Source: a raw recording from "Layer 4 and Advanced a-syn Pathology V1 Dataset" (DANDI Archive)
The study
Alpha-synuclein preformed fibrils, which seed Lewy-like aggregates, were injected into mouse primary visual cortex (V1), and neuronal calcium was later imaged there in living mice. One part covers layer 4 at 3-6 months after injection; this file belongs to the advanced-stage part, in Thy1-jRGECO1a mice at 11-13 months.

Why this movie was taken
It is one of many recordings made to follow V1 activity, here a spontaneous run (not a visual stimulation run) in mouse 1167, 11 months after injection. The file does not say whether this mouse got fibrils or was a control. Two-photon imaging of jRGECO1a, a red calcium indicator in excitatory neurons that brightens when they fire; it does not label aggregates. Left: fluorescence, fixed contrast. Right: same field, rise above each pixel's 30th percentile in this clip (dF/F), black 0% to white +56%; fine speckle is noise and embossed edges are tissue motion. Imaged at 10 Hz; four raw frames averaged per movie frame (0.4 s), so brief events are blurred; further smoothed in time and space and rigidly aligned. The clip covers 59.6 s (raw frames 16-615 of 3000). Bleaching is not corrected. Scale not recorded; the view may be rotated or mirrored.

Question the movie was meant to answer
What spontaneous calcium activity, if any, do excitatory neurons in this V1 field show over about a minute, where, when, and is it shared between cells?

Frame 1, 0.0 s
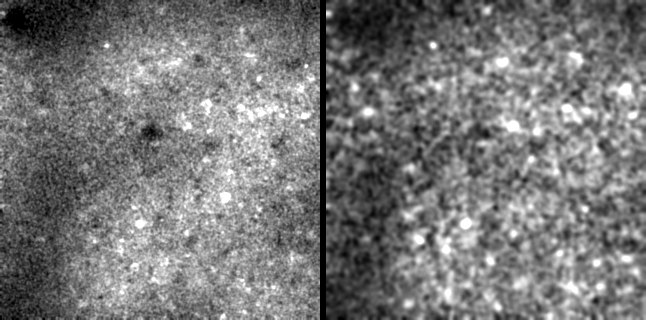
The system is a patch of primary visual cortex in a living mouse, where excitatory neurons express jRGECO1a. When such a neuron fires, voltage-gated channels admit calcium, the indicator binds it and brightens, then dims over hundreds of milliseconds as pumps and buffers clear the calcium. With no visual stimulation protocol running, activity should come from recurrent cortical and thalamic input, shaped by inhibition and arousal. The wider study asks whether seeded alpha-synuclein pathology alters this activity, but this animal's treatment is unknown and aggregates are unlabelled.

At the start, calcium is high across the patch: the field averages about 25% above its own low level, and a scattered minority of compact structures stands well above the raised neuropil mesh. Some of these are also bright in raw fluorescence. The brightest raw structure, below the centre, is raised too, slightly more than the tissue around it, so it probably responds to calcium. A few pinpoint bright puncta rise less than their surroundings, as expected if they hold much unresponsive or autofluorescent material. The compact sites could be small somata or cut dendrites, since cell outlines are unclear. Dark patches are probably vessels or unlabelled cell bodies. Several sites may therefore be active together, but one frame cannot establish shared firing, and uncorrected bleaching could itself make early dF/F look high across the tissue.

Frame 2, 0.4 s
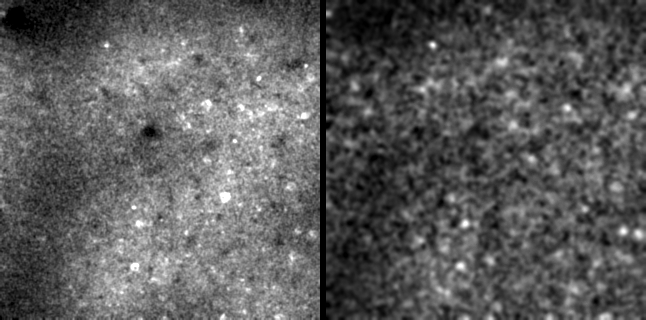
The calcium signal falls across the patch within 0.4 s: most of the compact sites raised at the start dim together, and the neuropil mesh between them sinks too, the field mean dropping from about 25% to 16% above its low level. This could be the tail of a shared burst of firing. In Thy1-jRGECO1a mice the signal in V1 neurons halves in roughly 110-180 ms once firing stops (PMC6181368), so calcium clearance is fast enough, and gradual bleaching is an unlikely sole cause of so steep a drop.

The fall is not uniform. One soma in the lower field stays strongly raised, while another just below it and a pair near one edge brighten further as their surroundings dim, so these neurons are firing out of step with the rest. Vessels keep their outline and the tissue barely moves, which favours calcium over a change of focus. The onset of the shared episode was not recorded, however, so its synchrony remains unproven.

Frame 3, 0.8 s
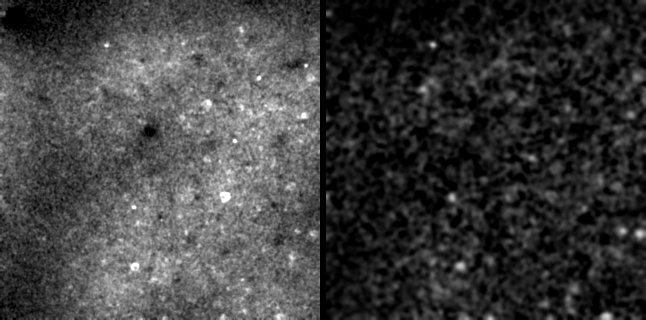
The patch keeps settling toward its low-calcium state. The neuropil mesh, still clearly raised 0.4 s ago, falls to about a quarter of its opening level, roughly 6% above its low point, and most remaining compact sites fade with it. Neuropil signal pools many dendrites and axons, so this second step fits the end of a shared burst, with pumps and buffers clearing calcium across the network. The lower soma that was outlasting the others has now dropped too, so it probably only stopped firing later.

A few sites hold out: its neighbour just below, the pair near one edge, and one or two elsewhere. The neighbour and the pair brightened while the rest of the field fell and are only now starting to dim, so they were probably still firing after the shared burst ended. None clearly brightens further. The dark, probably vascular spot and the smaller vessels keep their outline, so the fall is better explained by calcium clearance than by a change of depth, although so uniform a decline cannot by itself prove synchronous firing.

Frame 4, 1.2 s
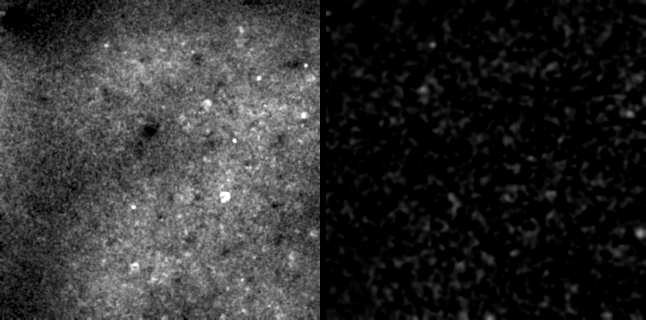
Most of the patch is now in its low-calcium state: the neuropil mesh breaks into faint flecks, and wide stretches sit at or below their own 30th percentile. Bleaching would make early frames look high, so a level this low this soon suggests that excitatory firing has probably paused after the opening burst, letting pumps and buffers finish clearing calcium.

The sites that had held out now mostly decay too, including the lower one. The edge pair separates: the inner member nearly vanishes while the outer stays modestly raised, as does another site higher along that side. These two neighbours therefore need not share activity, and no site clearly starts a new event.

The dark, probably vascular spot carries no indicator, so it stands out less sharply as the fluorescent neuropil around it dims. Its core and the smaller vessels keep their outline and the tissue shifts only slightly, so movement probably accounts for little of this fall.

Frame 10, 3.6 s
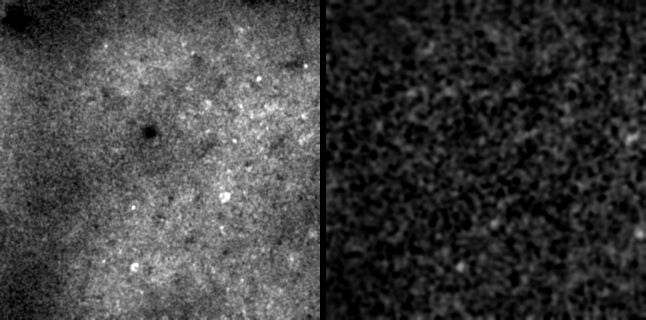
The patch passes through its quietest state and then begins to recover calcium. At 1.6 s, the neuropil is nearly silent, yet one compact site in the lower field starts to rise, peaks near 2.0 s and has largely faded by 2.8 s. A second site, nearer the lower border, follows about 0.4 s later. Such rises, lasting about a second against a quiet background, fit brief firing by individual neurons or their dendrites, without network-wide recruitment.

From about 2.4 s the neuropil climbs gradually across the field and is clearly raised by 3.6 s, when another lower site brightens in raw fluorescence too. This is the soma that fired late as the opening burst ended, now re-engaged. Bleaching cannot produce a rise, so distributed axonal and dendritic input is probably returning.

The outer edge site stays raised throughout, about 30-45% above its low level. That suggests continued firing or sustained calcium rather than one decaying transient.

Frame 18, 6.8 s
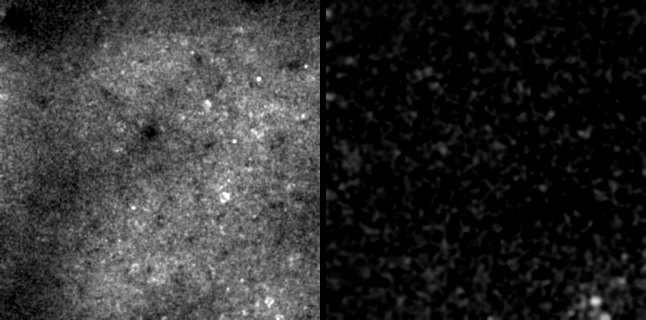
Excitatory activity rises across the patch and ebbs again, leaving a small active cluster at one lower corner. The neuropil climb continues to 4.0 s, when the lower site that had begun brightening at 3.6 s flashes; by 4.8 s that site has fallen back to a dim ring. The ring suggests a soma whose nucleus excludes the indicator, as expected for a version carrying a nuclear export signal (PMC6181368).

As the neuropil subsides, other compact sites appear in turn: several scattered ones at 4.8 s, then one in the upper field, strongest at 5.2-5.6 s. Staggered peaks suggest neurons joining a loosely shared active period rather than one synchronous burst. In the corner, a border site is brightest at 6.0-6.4 s, a close neighbour has risen by 6.8 s, and the mesh around them stays raised, probably from local recurrent or shared input.

The vessels keep their outline as the neuropil rises and falls, so these changes are unlikely to be shifts of focus.

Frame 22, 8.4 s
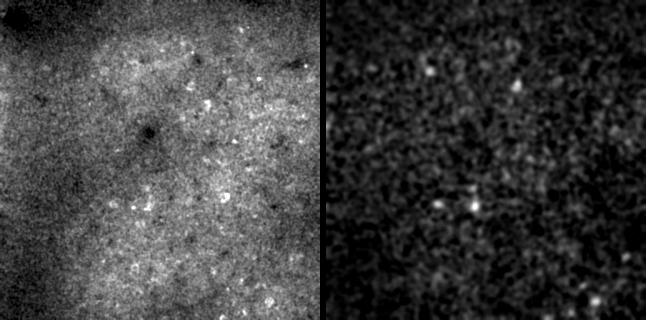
The patch drops into another brief lull, then excitatory neurons are recruited again, this time in steps. Neuropil calcium is lowest around 7.2 s, and the border site in the corner fades, while its neighbour stays raised throughout and is strongest near 8.0 s. That neighbour probably keeps firing rather than simply decaying, since indicator clearance alone should have dimmed it over more than a second.

An upper site brightens by 7.6 s, before the neuropil has clearly climbed. By 8.0 s the mesh rises and a small central-lower group joins; another upper site is clear at 8.4 s. Single cells leading a wider rise suggest growing recurrent or shared input, with neurons joining over about a second rather than synchronously. The leading site is the one that was active at 5.2-5.6 s, so it may simply be an easily recruited cell.

Several active sites also appear as small rings or arcs in raw fluorescence, which fits somata.

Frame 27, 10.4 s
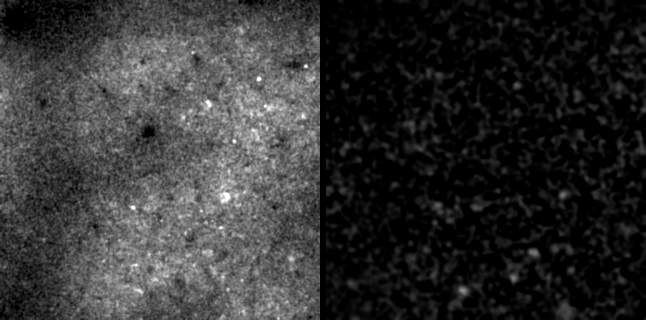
The active period ends as excitatory neurons drop out one by one over about two seconds, and the patch returns to a low-calcium state. The central-lower group fades first, with its brightest member already dimmer by 8.8 s. A site at the upper left, joined at 8.8 s by a weaker neighbour, fades from 9.2 s. The other upper site holds its level to 9.2 s, then declines gradually through 10.4 s. That plateau suggests continued firing, and its slow tail probably reflects dwindling firing, since the indicator itself would follow a sudden stop within a few tenths of a second.

Neuropil stays raised to 8.8 s and sinks from 9.2 s, so the shared input probably wanes while this last cell is still active. Around 10.0 s, two or three weak sites emerge near the lower border in the quiet mesh, again suggesting sparse firing without wide recruitment.

The corner neighbour loses about half its signal by 8.8 s and the rest by 9.2 s. Thy1-jRGECO1a signals in V1 halve in roughly 110-180 ms (PMC6181368), so this is what an abrupt end to firing should look like.

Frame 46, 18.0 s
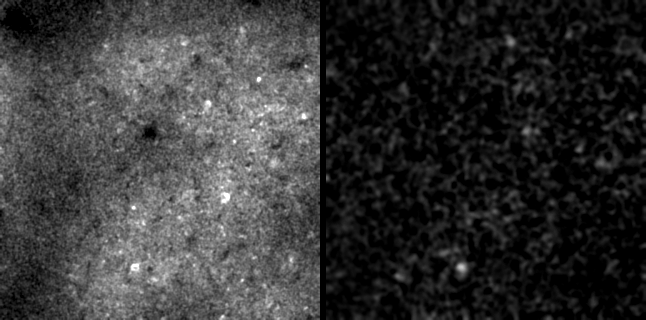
Excitatory firing stays sparse for most of this stretch, with one modest, shared rise and a few single-cell events. Calcium is low across the neuropil at 11.6 s, climbs over much of the patch from 12.4 s with a few compact sites standing out, peaks at 13.2-13.6 s at about 5% above its low level and sinks again by 14.4 s. This is probably a slightly weaker return of the distributed input behind the earlier active periods.

At 14.4 s, against the quieter mesh, one upper neuron or process flashes; it is gone by 15.6 s, which fits brief firing. A lower soma, the one that flashed at 4.0 s, begins at 16.8 s, is strongest at 17.6 s and is already declining at 18.0 s, while the neuropil rises only slightly. Its bright ring around a dim centre fits a nucleus without indicator. Nearby bright structures hold steady through both events, so local firing explains them better than a depth shift.

Different cells thus lead at different times, with little sign of synchronous recruitment. A few weak upper sites are also raised at 17.2-18.0 s.

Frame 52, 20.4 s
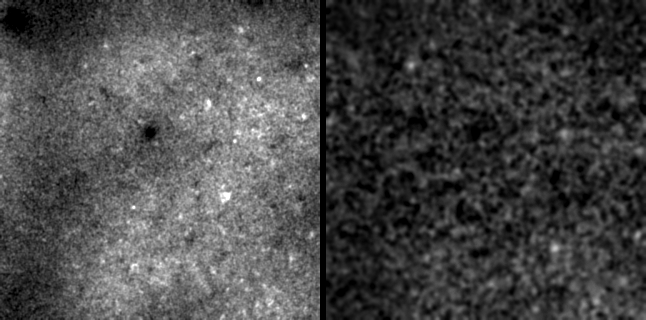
The patch passes through another lull, then excitatory activity returns, with one neuron leading a broad neuropil rise. The lower soma, already past its peak at 18.0 s, loses most of its remaining signal by 18.4 s, and the weak upper sites fade rather than joining it, so that event stayed local. Neuropil calcium is lowest around 18.8 s.

At 19.2 s two adjacent sites near a lower corner begin to rise. One, the corner soma active at 6.8-8.4 s, becomes intense by 19.6 s and stays so at 20.0 s, while its partner remains weak, so even close neighbours are recruited unequally. The neuropil starts climbing around them and along the lower field, then is raised across the patch by 20.4 s, too broad a rise for one cell to explain; shared recurrent or long-range input is more likely. A lower site strengthens with it, and an upper one emerges.

The corner neuron has lost about half its signal by 20.4 s, when a dim ring remains against the raised mesh. That pace fits an end to its firing followed by ordinary calcium clearance.

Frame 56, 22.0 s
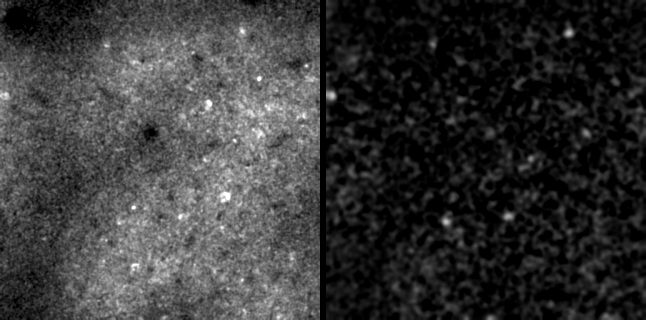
Three widely separated excitatory neurons or processes become active together as the broad neuropil rise ends. A central-lower site begins at 20.8 s, with an upper site faintly visible. Both are intense at 21.2-21.6 s and have dimmed by 22.0 s. A third, at the lateral edge of the field, appears at 21.2 s, is strongest at 21.6 s and then weakens. This overlap, with onsets a few tenths of a second apart but all three at or near peak by 21.6 s, is the clearest sign so far of shared timing among individual cells. Common input may have recruited them, although one coincidence could be chance.

The neuropil is highest at 20.4-20.8 s, then sinks steadily, to less than half of that by 22.0 s. These cells therefore fire late in the period of shared input, and their dimming fits pumps and buffers clearing calcium. The lower and upper sites from 20.4 s have already faded. Near the central-lower cell, another site is still raised at 22.0 s in the quieter mesh, so recruitment continues sparsely.

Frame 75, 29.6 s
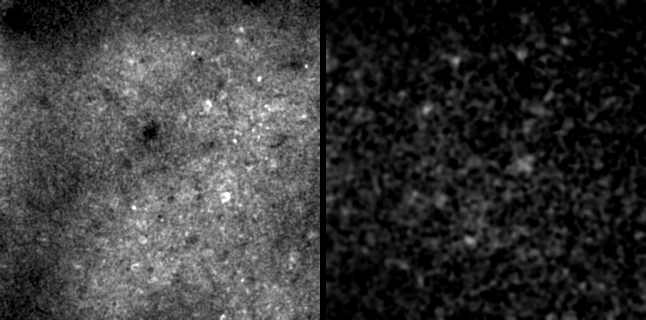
Excitatory activity moves between small groups of neurons, with a modest rise across the wider patch and a weaker one after it. The cells active at 22.0 s are quiet by 23.2 s, when a cluster near a lower corner lights up against low neuropil calcium, probably through local shared input. The cluster has largely faded by 24.4 s, when a single central site flashes.

Neuropil then climbs over much of the field and peaks at 25.2 s. A different central-lower site is intense at 24.8-25.6 s, weaker sites appear above it and part of the corner is active again. As this rise subsides, the lower soma that fired at 17.6 s fires again alone, strongest near 26.4 s and nearly gone by 27.6 s. Prominent raw structures hold steady through these events, favouring firing over a depth shift.

From 27.2 s the neuropil recovers weakly and unevenly and stays modestly raised to 29.6 s with few compact sites. One diffuse patch overlies the central site that flashed at 24.4 s, suggesting that the same cell or its surrounding processes have been re-engaged. Separate groups therefore take turns, without field-wide synchronous recruitment of cells.

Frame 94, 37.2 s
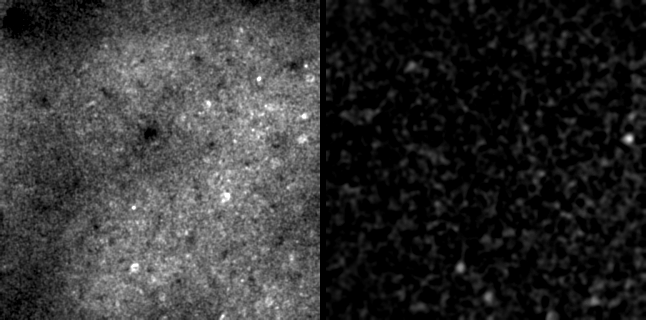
Excitatory activity shifts between regions of the patch, then contracts to single cells. At 30.0-30.8 s four separated neurons in the lower field fire together: they rise within 0.4 s of one another, all peak at 30.4 s and decline together, bright in raw fluorescence too, while the neuropil is only modestly raised. This is the tightest shared timing among cells so far and fits a small ensemble driven by common input, although one such event could be coincidence. By 31.2 s most have faded, and by 32.4 s raised neuropil and active sites are concentrated in the upper lateral field. Each region's cells therefore probably share an input that does not engage the whole patch at once.

The patch is quiet at 33.6 s, and a weak neuropil rise at 34.4-34.8 s brings only a few sites with it. At 36.0 s, with neuropil at its lowest, the recurring lower soma is intense. By 37.2 s it is fading while a lateral neuron brightens. That lateral site was also active at 32.0-32.8 s alongside a close neighbour, which now stays weak, so their coupling looks inconsistent. The bright central-lower structure and vascular spot stay recognisable, making firing likelier than a depth shift for these isolated events.

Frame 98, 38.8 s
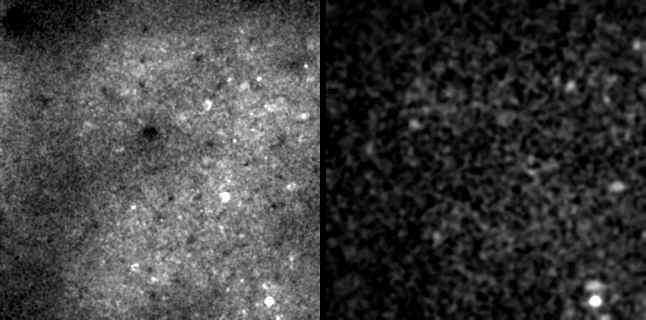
Excitatory activity passes from isolated neurons to a corner group, then to a broad neuropil rise. The lower soma is quiet by 37.6 s, while the lateral neuron stays bright until then and fades gradually through 38.4 s, as expected when firing stops and pumps and buffers clear its calcium.

In the lower corner, two weak sites are active from 37.6 s. The adjacent soma that led the rise at 19.2 s joins at 38.4 s and is intense at 38.8 s, when the site directly above it is climbing but has reached only about half its level. Neuropil begins climbing in the upper field by 38.4 s and is raised across the patch by 38.8 s, most of all on the corner's side, with an upper site brightening and a lateral one appearing. The corner's early activity probably reflects local input that precedes, but need not cause, this shared rise.

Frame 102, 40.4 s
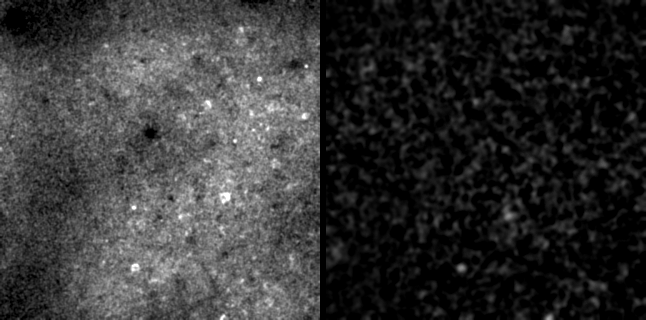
Two neighbouring excitatory neurons in the corner become strongly active together at the height of the neuropil rise, then the patch falls quiet. The upper cell, about half as bright as its partner at 38.8 s, matches it by 39.2 s, so their recruitment is staggered by about 0.4 s. Both stay intense to 39.6 s, probably under shared input, and neuropil calcium is highest in the part of the field around them.

Neuropil calcium wanes first in the upper field, lingers in the central and lateral field through 39.6 s alongside a few weak sites, and is low nearly everywhere by 40.4 s. The lateral cell fades gradually from 39.6 s, as calcium clearance predicts. The recurring lower soma rises as the others decline, is clear at 39.6-40.0 s and weakens by 40.4 s, so it fires late.

The corner pair declines together, to dim rings at 40.0 s and fainter ones at 40.4 s. Their signal halves within each 0.4 s step, which is within reach of jRGECO1a clearance once both cells stop firing.

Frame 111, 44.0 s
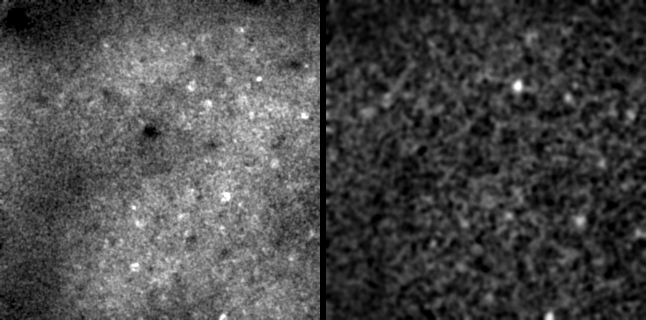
Excitatory firing continues as sparse single-cell events in a quiet patch, then a broad neuropil rise returns. As the lower soma from the last note fades, a central-lower site peaks near 40.8 s. This is the same site that peaked at 21.6 s. By 41.6 s it has faded and a different central neuron is intense, with a weaker site below it. Both are nearly gone by 42.4 s, within the range expected of jRGECO1a clearance after brief firing.

Neuropil calcium is very low at 42.8-43.2 s, yet an upper neuron is already raised at 43.2 s and intense at 43.6 s, when the mesh has barely begun to climb. By 44.0 s neuropil is raised across the patch, and a few weaker lateral sites and one at the lower border stand out. As at 19.2 s, a single cell precedes a wider rise. It is also the upper cell that led the rise at 7.6 s, so shared input probably reaches it early or recruits it easily; one cell is unlikely to drive the whole field.

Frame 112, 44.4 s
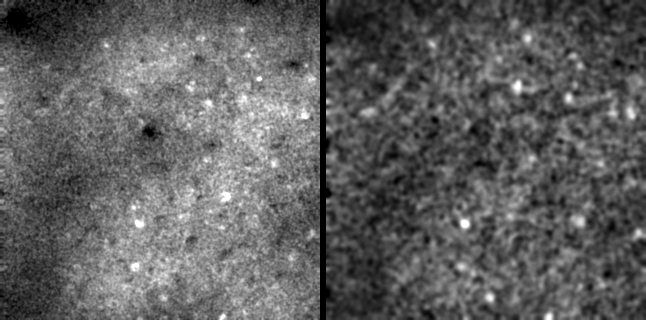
The shared activity deepens and recruits more excitatory neurons. Neuropil calcium climbs further across most of the patch, from about 10% to 17% above its low level, and a lower soma that was only partly raised at 44.0 s is now intense in both dF/F and raw fluorescence. The upper neuron that led the rise stays active, while several upper and lateral sites and two weaker ones near the lower border strengthen or appear. The central-lower lateral site holds its level. Individual cells thus join about 0.4 s apart within one broad rise, which fits common input that drives neurons at different latencies rather than as a synchronous volley.

Thin linear signals stand out too, one running from an active lateral site and another on the opposite upper side, where it was already faint at 44.0 s. They could be calcium-filled dendrites or axons, or tissue along a vessel changing calibre. The tissue hardly moves between these frames, so motion edges are a less likely explanation for them or for the new sites.

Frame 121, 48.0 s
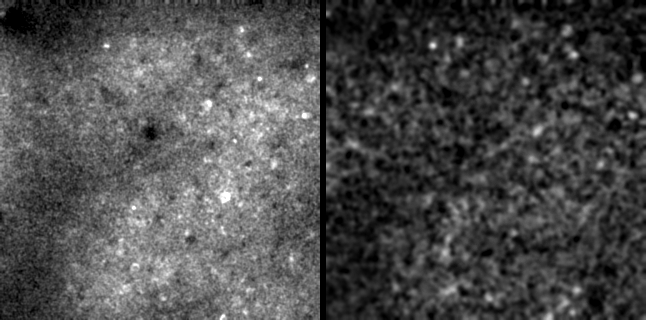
The shared active period is long and strong, lasting about four seconds, with excitatory neurons taking turns within it. Neuropil calcium holds a plateau near 20% above its low level from 44.8 to 46.0 s, is still high at 47.2 s and has fallen by 48.0 s only to about half the plateau, as high as the peaks of the rises at 4, 20 and 39 s. Meanwhile a lateral site and a lower-border soma are intense at 44.8-45.6 s, a central pair stands out at 45.6-46.4 s, and an upper lateral neuron is strongest at 46.8-47.2 s. This sequence again suggests prolonged common input that recruits cells at different latencies.

The lower soma stays intense to 47.2 s, then weakens through 48.0 s. A plateau of nearly three seconds far outlasts jRGECO1a decay, so it probably kept firing as others dropped out. Within the central pair, the lower cell leads and the upper lingers, so neighbours overlap without matching.

The linear signal beside the lateral site has gone by 44.8 s, while the one on the opposite side lingers to about 45.2 s. A calcium-filled process can fade that fast, so its nature remains open.

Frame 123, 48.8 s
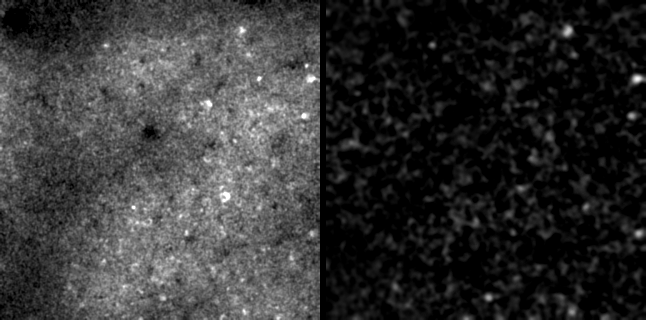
The shared active period ends now, leaving a few excitatory neurons or processes active against a quiet patch. Neuropil calcium sinks in two steps, to about 7% above its low level by 48.4 s and then to near baseline almost everywhere by 48.8 s. This fits shared input stopping while pumps and buffers clear residual calcium.

Against that fall, an upper site and a lateral-edge site brighten by 48.4 s and remain strong at 48.8 s, in raw fluorescence too. The edge site is the upper lateral neuron that was strongest at 46.8-47.2 s, so it dips for less than a second and fires again rather than joining late. The edge site's neighbour just below stays only modestly raised, and another site lower on that side emerges. These cells therefore fire as the shared input ends, probably through local input, without recruiting the network.

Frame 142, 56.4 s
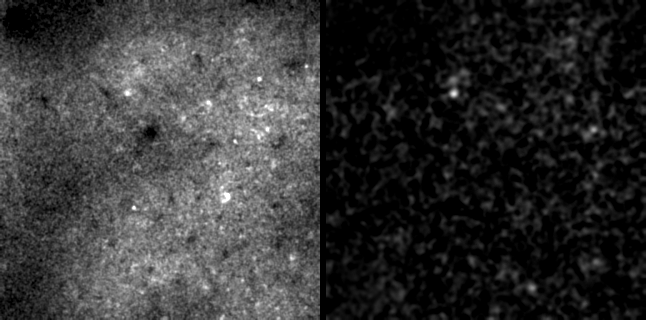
Excitatory activity flares briefly in scattered cells, falls into one of the clip's longest lulls, then returns region by region. By 50.0 s the upper and edge sites from the last note have faded, and new ones are intense: an upper pair, an upper lateral site, one on the opposite edge and one in a lower corner, amid modest neuropil calcium. By 51.2 s only two of these remain clear, and raised neuropil is largely confined to the upper field, while a single central site emerges and is clearest at 51.6-52.0 s.

From 52.8 to 54.0 s the patch is nearly silent except for one strongly active site at the lower border and a few weak ones. The lull is as deep as the early ones, and neuropil then recovers in the central and lower field by 55.2 s and in the upper lateral field by 56.4 s, so bleaching does not explain it; shared input probably waned and returned.

At 56.4 s the weaker member of the 50.0 s upper pair is re-engaged without its former partner, so again neighbours are not reliably coupled.

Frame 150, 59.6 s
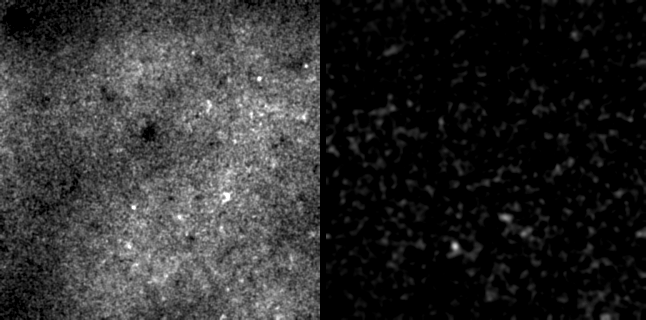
The patch stays in a low-calcium state, with a weak, mainly lateral neuropil rise and a few active cells. The upper site from 56.4 s fades by 56.8 s, as the neuron or process at the lower border that was active around 53 s begins to rise again. It is intense in dF/F and raw fluorescence at 57.6-58.0 s, outlasting a single brief transient, so it probably fires repeatedly before calcium clearance dims it by 58.4-58.8 s. Two upper lateral sites are active at 57.6 s and fade gradually, while neuropil calcium, only about 2% above its low level on average, spreads from the lateral side across more of the field by 58.0 s.

By 59.2 s the neuropil has sunk, yet two lower sites emerge; one strengthens by 59.6 s, again showing local firing without wide recruitment. This final lull is no lower than the first one, so bleaching has been slight.

Over the minute, broad neuropil rises recur with mostly staggered, sparse recruitment, suggesting loosely shared input with only occasional near-synchronous groups. This clip alone cannot link the pattern to alpha-synuclein.

